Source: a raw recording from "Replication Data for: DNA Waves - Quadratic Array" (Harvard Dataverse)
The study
Cell-free polymer physics. The authors push solutions of purified, fluorescently stained DNA through a microfluidic channel with a square array of fixed micropillars and film them by widefield fluorescence. Nothing is alive or enzymatically active.

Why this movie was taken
It is one of many recordings in which DNA length (1 to about 166 kbp), concentration, buffer and pressure vary; it was not picked for what it shows and may be uneventful. Here: 5 kbp DNA, 422 ng/uL, 5x TE with beta-mercaptoethanol (inferred 3%), nominal 50 mbar; when pressure was switched on or off is unknown. The same solution was also filmed at 10, 100, 500 and 1500 mbar. Single grey panel, 10x, mid-array (inferred from file name): grey is DNA-bound dye (YOYO-1), brightness roughly following local DNA amount and illumination; pillars (pitch about 18 um) and walls are dark. About 1.60 um/pixel (inferred). 225 frames, 42.1 ms apart, 25.26 to 34.69 s of a 60 s recording; pairs of raw frames averaged; fixed contrast, gamma 0.8. Single molecules are not resolved, flow direction along the channel is not recorded, and fluid can pass several pillars between frames.

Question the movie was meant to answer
How is the DNA fluorescence distributed among the pillars under this condition, and does it change over time or stay uniform?

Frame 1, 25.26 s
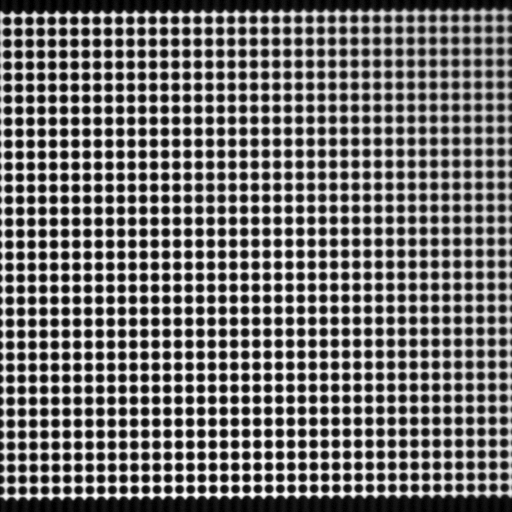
The system is a crowd of purified 5 kbp DNA molecules in buffer, pushed through a square forest of fixed pillars. Each molecule has a contour length of about 1.7 µm and, at rest, should form a coil only a few tenths of a micrometre across, far smaller than the gaps. Coils of 5.9 kbp DNA begin to overlap near 150 ng/µL and entangle only near 900 ng/µL [PMC6432451], so at 422 ng/µL these overlap a few-fold but are barely entangled, if at all. Flow between pillars repeatedly shears and stretches such chains, and entropy recoils them. In other work, long, concentrated DNA driven faster than it can relax stores elastic stress and gathers into travelling waves, but DNA shorter than the spacing between pillar rows formed none [PMC10893274]. Coils this short should relax within perhaps tens of milliseconds, so the recording asks whether nominally 50 mbar is enough to disturb them.

For now the DNA appears evenly mixed: YOYO-1 signal forms no strands or bands, and the pattern repeats from one unit cell to the next. The narrow gaps look weaker than the open crossings, as blur from the pillars would make them, and the two ends of each pillar match, so no one-sided wake shows. The roughly tenth dimming toward one end is smooth and ignores the pillars, so uneven illumination probably explains it better than DNA depletion. One frame cannot show whether the solution is flowing.

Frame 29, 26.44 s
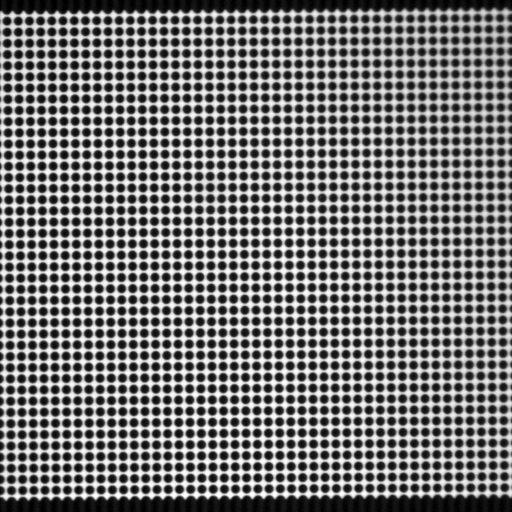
The DNA solution is flowing steadily while staying evenly mixed. Very faint unevenness in the YOYO-1 signal, a few tenths of a percent at most, drifts along the lanes from the dimmer end of the field toward the brighter one at about 300 µm/s on average and a little over 500 µm/s in the fastest streams. The DNA therefore passes roughly 16 pillars a second, yet no band, wave or depleted wake grows in these 1.2 s.

That span is probably dozens of relaxation times or more for 5 kbp coils, so an instability that was already established and slow enough for the camera would have had time to show itself. Diffusion is unlikely to be hiding one: even if overlapping chains spread together at several µm²/s (my estimate), they move only a few micrometres in this time, too little to erase unevenness spanning several pillars.

The simplest reading is that any stretching around the pillars relaxes before stress can build up and concentrate the DNA. The dimming toward one end stayed fixed while fluid passed through it, which fits uneven illumination.

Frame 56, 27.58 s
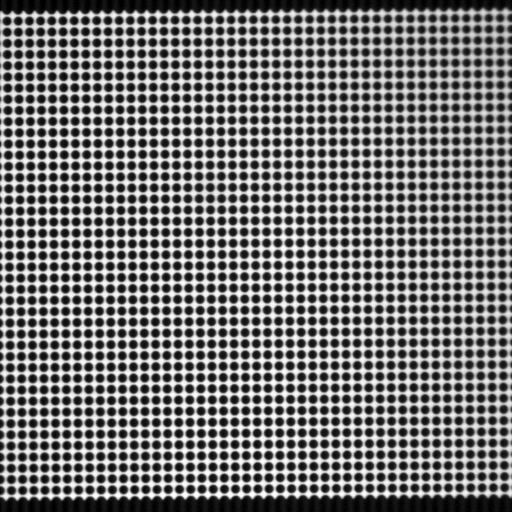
The moving DNA solution stays well mixed, and a single passer-by now shows its flow directly. At about 26.5 s a tiny spot that lowers the YOYO-1 signal by only some 2% enters one lane from the dimmer end and rides along it at about 400 µm/s, nearly one pillar per frame. It is probably a small particle or bubble that excludes DNA. It keeps to its lane without snagging, as expected of smooth flow without sideways surges. The surrounding DNA forms no band or wave.

The pillars do not appear to be collecting DNA either. Molecules that stuck or snagged should build up as bright rims or one-sided caps, and none develop. That fits coils much smaller than the gaps, which can probably slip past without hooking for long.

The signal hardly fades, by less than a tenth of a percent so far. At this speed flow replaces the DNA in view every two to three seconds, so renewal by fresh molecules probably contributes. Beta-mercaptoethanol, which scavenges oxygen radicals, may also protect the dye.

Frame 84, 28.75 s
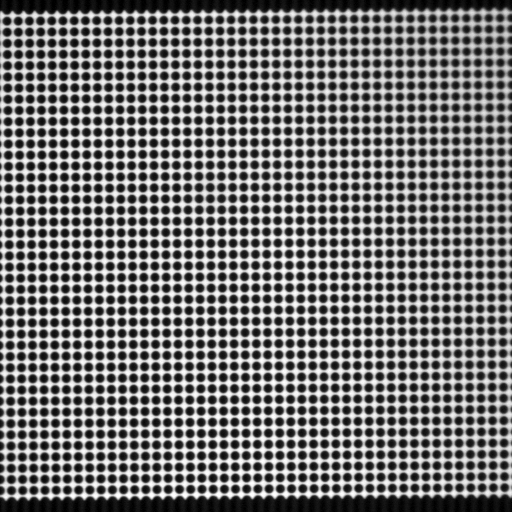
The DNA solution keeps streaming evenly, with no band, wave or pillar-bound deposit. The small DNA-poor spot finishes its crossing and leaves at the brighter end at about 28.5 s, roughly 2 s after it entered. It stayed in one lane throughout at a nearly constant speed, so flow in that lane neither stalled nor surged noticeably.

The side walls add a separate check. In other work, flowing polymers can drift away from walls and leave a depleted layer, because a stretched chain is pushed off a nearby surface by the fluid it disturbs. Here the outermost lanes are as bright as their neighbours or about 2% brighter, so no depletion a lane or more wide is evident. Since the fluid is moving, this fits 5 kbp coils that are stretched only weakly, or too briefly, to be sorted across the channel, although a micrometre-thin layer would be lost in the optical blur.

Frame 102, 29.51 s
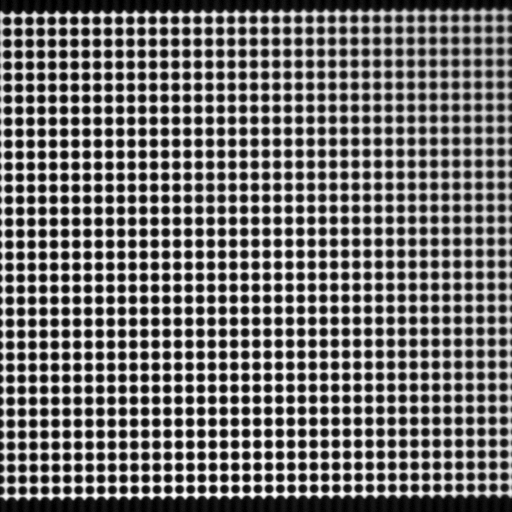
The DNA solution did not visibly change, so it has now streamed evenly for about 4.3 s. Its faint unevenness still drifts at about 300 µm/s, and the YOYO-1 signal keeps the same level everywhere, with no patch forming or persisting.

This continues to favour 5 kbp coils that recoil before enough stress builds up to gather them. On average the DNA moves less than one pillar spacing between frames, so a DNA-rich band several pillars wide would be caught repeatedly as it crossed the field, and lasting differences between neighbouring lanes would survive too. Neither appears, even at the level of a few tenths of a percent. Widefield imaging sums DNA through much of the channel depth, however, so layers stacked between floor and ceiling could go unseen.

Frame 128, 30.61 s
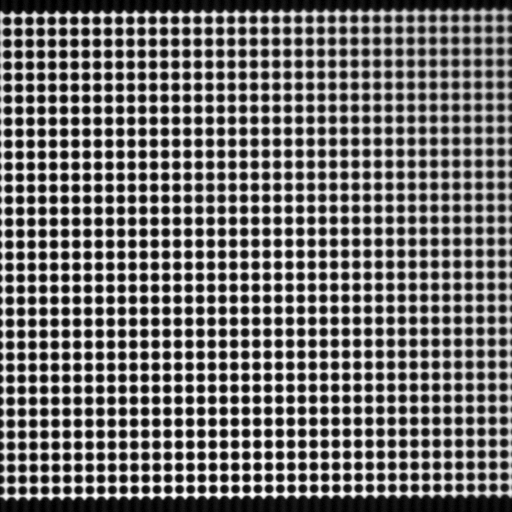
The DNA solution did not visibly change, so it has now streamed evenly for about 5.3 s at an unchanged pace. YOYO-1 signal remains steady in every lane and pillar gap, and the small differences between frames are spread equally over the whole field, as expected of camera noise rather than of DNA gathering in one place.

Besides fast recoil, the crowd's own osmotic pressure probably helps keep it even. Overlapping chains resist being squeezed together, so any dense patch tends to spread. For flow to gather the DNA, elastic stress would have to outweigh that resistance. With chains this short at nominally 50 mbar it apparently does not, at least at scales this movie resolves, although the balance itself is inferred rather than seen.

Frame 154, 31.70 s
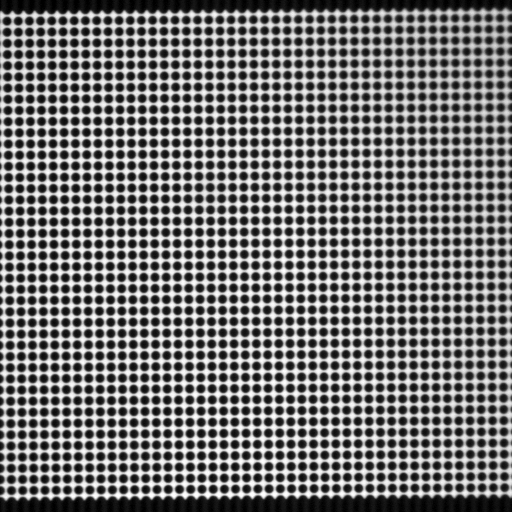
The DNA solution did not visibly change, so it has now streamed evenly for about 6.4 s. YOYO-1 signal stays steady in lanes and gaps, and the faint differences that drift past leave no patch or band.

The chains' memory can be compared with the time between pillars. DNA of about 42 kbp relaxes in roughly 0.1 s when dilute [PMC6432451], and lambda DNA (48.5 kbp) was given 1.43 s in related pillar-array work [PMC10893274]. Scaling these down by length gives about 3 to 30 ms for 5 kbp. At the speeds seen here the DNA meets a new pillar about every 35 to 60 ms, so it can largely recoil in between. By the same scaling, the longest DNA in the study, about 166 kbp, should remember a stretch hundreds of times longer. Short memory may not be the whole story: the same solution at nominally 1500 mbar also shows no waves. Related work found none when DNA was shorter than the spacing between pillar rows [PMC10893274], and 1.7 µm chains fall far below 18 µm.

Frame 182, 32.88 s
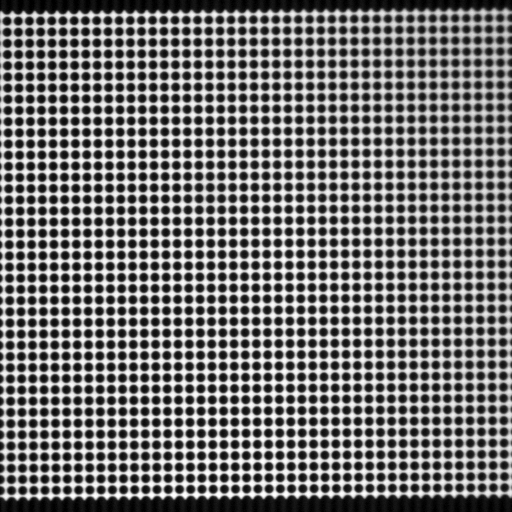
The DNA solution did not visibly change, so it has now streamed evenly for about 7.6 s. YOYO-1 signal remains steady between the pillars, and no patch wide enough to span several of them forms or travels.

The buffer probably contributes to this evenness. At 422 ng/µL the DNA carries only about 1.3 mM phosphate, whereas 5x TE nominally supplies about 50 mM Tris and 5 mM EDTA. Those ions should screen the backbone charge within a nanometre or two, so the DNA's own counterions should add to the crowd's osmotic resistance far less than they would in low-salt buffer. EDTA also binds magnesium and similar ions, which could otherwise help hold chains together. No bright clumps ride past with the flow, consistent with DNA that stays dispersed, although clumps too small or faint for this magnification could be missed.

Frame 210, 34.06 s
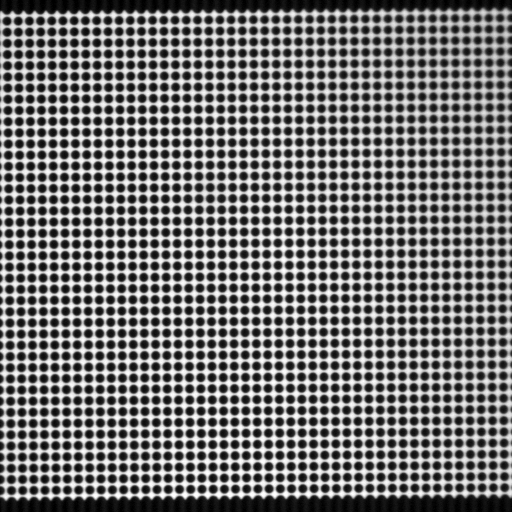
The DNA solution did not visibly change, so it has now streamed evenly for about 8.8 s, still at about 300 µm/s on average. YOYO-1 signal remains steady in lanes and pillar gaps, with no lasting patch or travelling front.

The crowd's density helps explain why the DNA looks so smooth although its molecules are moving both thermally and with the flow. At 422 ng/µL I estimate nearly 80 molecules of 5 kbp per cubic micrometre, about a quarter of a micrometre apart. Each pixel therefore sums a few hundred molecules for every micrometre of depth, and chance comings and goings largely average out. The faint graininess that does drift past may be what is left of them, or slight unevenness in mixing or staining. Stronger unevenness would need very many chains to shift together, as in a flow-driven instability, and none appears. This supports a uniform, steady distribution in moving fluid at nominally 50 mbar.

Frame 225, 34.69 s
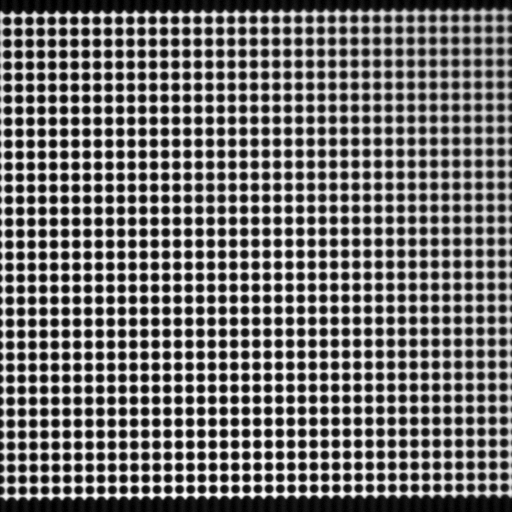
The DNA solution did not visibly change, so the movie ends as it began: over about 9.4 s the DNA streamed through the array while YOYO-1 signal stayed steady in lanes and pillar gaps, with no lasting band, wave, growing wake or pillar-bound deposit. Its overall level fell by only about a quarter of a percent. At nominally 50 mbar, the 5 kbp DNA is therefore uniform and steady at the scales resolved here.

In an overlapping crowd, dense patches spread by cooperative diffusion, as osmotic pressure pushes the chains apart together, probably at several µm²/s. Even so, that moves DNA only about half a pillar spacing in the whole recording, while flow carries it across the field in two to three seconds. Diffusion is thus too slow to smooth out broad unevenness before it leaves.

The likeliest explanation is that these short chains recoil before elastic stress can gather them, and are too short to link one pillar row with the next. The movie shows the flow and the evenness, but not the recoil itself.

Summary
The system is a cell-free crowd of purified 5 kbp DNA in buffer among fixed pillars. Each molecule should form a coil a few tenths of a micrometre across, far smaller than the gaps, and at 422 ng/µL neighbouring coils overlap a few-fold without being strongly entangled [PMC6432451]. When such a solution flows, the pillars stretch the chains and entropy recoils them. In other work, long, crowded DNA driven faster than it can recoil stores elastic stress and gathers into waves [PMC10893274].

Here the solution flowed but nothing of that kind appeared. Faint unevenness, a few tenths of a percent at most, drifted from the dimmer end of the field toward the brighter one at about 300 µm/s on average, and one tiny DNA-poor spot rode a single lane at about 400 µm/s between 26.5 and 28.5 s. From 25.26 to 34.69 s the YOYO-1 signal stayed steady, falling by only about a quarter of a percent, with no band, wave, growing wake or pillar-bound deposit. The smooth dimming toward one end stayed fixed and looked the same at 10 and 100 mbar, so it is probably uneven illumination.

The likeliest explanation is that these short chains recoil within about 3 to 30 ms, mostly before the next pillar arrives 35 to 60 ms later, while osmotic pressure resists crowding. Their 1.7 µm length, far below the 18 µm pillar spacing, may matter as much: the same solution at nominally 1500 mbar also showed no waves.

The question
The DNA fluorescence is distributed evenly among the pillars and stays so while the solution flows. The frames at 25.26, 27.58, 30.61, 32.88 and 34.69 s show the same YOYO-1 pattern, repeating from one unit cell to the next apart from the fixed dimming. The narrow gaps are weaker than the open crossings, as pillar blur would make them, and this did not change.

The movie answers this clearly for broad or lasting changes within these 9.4 s: a travelling band of even 0.2% would have stood out. It answers only partly for small patches carried past, and not for layers stacked in depth. It does not show why the DNA is even, because stretching and recoil are not resolved.

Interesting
1. A tiny spot with about 2% less signal crossed the field in one lane without snagging or changing lanes. I am sure it moved with the fluid, but unsure what it is: a particle, a bubble or a small DNA-poor pocket. Brightfield imaging alongside fluorescence would tell, and tracer beads would map the flow around each pillar.

2. The pillars collected no visible DNA: no bright rims or caps grew. Gaps lying along the flow were about 9% weaker than gaps across it, but this was constant, reversed at 500 and 1500 mbar, and followed a change in image sharpness, so focus may explain it. I am fairly sure there was no large build-up, but unsure about the gaps. Refocused or confocal stacks at each pressure would separate optics from DNA.

3. The lanes beside the side walls were as bright as their neighbours or about 2% brighter, so no lane-wide depletion is evident despite the flow. Weakly stretched chains may not migrate from walls. I am moderately sure of the observation, but a micrometre-thin layer would be blurred away. Confocal imaging at several pressures and at rest could test this.

